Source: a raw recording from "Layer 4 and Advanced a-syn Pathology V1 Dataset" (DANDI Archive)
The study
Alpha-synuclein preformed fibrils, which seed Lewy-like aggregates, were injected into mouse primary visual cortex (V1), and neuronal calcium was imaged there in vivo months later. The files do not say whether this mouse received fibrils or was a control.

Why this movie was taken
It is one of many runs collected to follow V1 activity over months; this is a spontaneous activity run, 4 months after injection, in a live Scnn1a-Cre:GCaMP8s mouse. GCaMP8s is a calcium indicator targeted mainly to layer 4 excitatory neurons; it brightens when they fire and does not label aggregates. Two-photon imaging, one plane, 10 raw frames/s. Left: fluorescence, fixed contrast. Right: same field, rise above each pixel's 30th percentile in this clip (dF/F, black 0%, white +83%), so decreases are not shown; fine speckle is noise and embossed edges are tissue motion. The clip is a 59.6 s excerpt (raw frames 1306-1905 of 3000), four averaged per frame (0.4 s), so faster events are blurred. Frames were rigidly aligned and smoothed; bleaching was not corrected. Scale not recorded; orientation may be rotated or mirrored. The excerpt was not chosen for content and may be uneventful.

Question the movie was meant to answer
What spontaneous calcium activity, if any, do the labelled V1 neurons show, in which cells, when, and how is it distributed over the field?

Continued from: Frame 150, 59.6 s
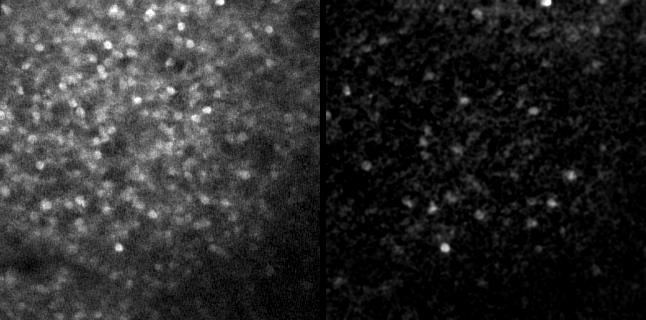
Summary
These mostly layer 4 excitatory neurons receive thalamic input to V1, amplify it through recurrent connections and pass it to the upper layers. Spiking admits calcium, which GCaMP8s reports; the signal fades as calcium is cleared. Throughout the minute, activity stays sparse, with about 5% of well-resolved somata clearly raised at a time, and leadership moves among cells, some of which return. The neuron that leads at 0 s is active again near 4.8, 10.8 and 16.0 s. One field-edge neuron is raised from 4.4 to about 11 s, from 16 to about 31 s, and again around 36 s. Other cells lead at 5.2, 12.0, 16.8, 31.6, 36.4, 41.2 and 59.2 s. Diffuse signal, probably largely from axons and dendrites, waxes and wanes over seconds. It nearly vanishes around 10.8, 18.8, 21.6, 30.0, 35.2 and 39.4 s and surges at 16.4 and 36.4 s. The strongest phase runs from 41 to 51 s, with diffuse peaks at 42.0, 48.4 and 49.6 s and the most active cells, about one in eight, at 48.4 s.

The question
The movie answers much of it. It clearly shows spontaneous activity: compact somata rise strongly above their own baselines, while most labelled cells stay near theirs at any moment; just under half become clearly active at least once. Active cells are dispersed, mainly in the densely labelled region, with others at its border, at the field edges and on the dimmer side (0.0, 8.8, 41.2, 59.6 s). A few cluster beside the field-edge neuron from about 19.6 to 28.4 s. Signals last from under two seconds to more than ten, with staggered onsets and no field-wide somatic burst. Quiet on the dimmer side is uncertain, and motion, averaging and the display limit hide spike counts and weak events. Any effect of alpha-synuclein cannot be judged.

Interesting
Some somata stay bright for many seconds, including a dense-region soma strong from about 46 to 56 s. This could mean sustained firing, or slow calcium clearance in unhealthy or over-expressing cells. I am confident of the plateaus, not their cause. Targeted electrical recording during imaging, compared across fibril and control mice, would separate these.

The number of active somata follows the diffuse signal moderately (correlation about 0.6), and two other recordings of this dataset behave alike, yet single cells fire in the lows (28.8–29.6 s). Shared slow drive probably raises the chance of firing while local input decides which cells respond; in other V1 imaging, neuropil is likewise far more coherent than somata [PMC5519560]. Slow focus drift is present, but quiet somata rise and fall together with the fast diffuse changes and keep their pattern, so focus shifts are unlikely to be their main cause; a general brightness or blood-related change is not excluded. My confidence is moderate. Pupil and locomotion tracking with a calcium-independent marker would test it.

Neighbours sometimes become active together and then diverge, as in the touching pair at 28.8–33.2 s and the edge cluster. They may share input, but signal spill, motion or chance could explain it; confidence is low. Neuropil-corrected correlations across all runs, tested against shuffled positions, would help.

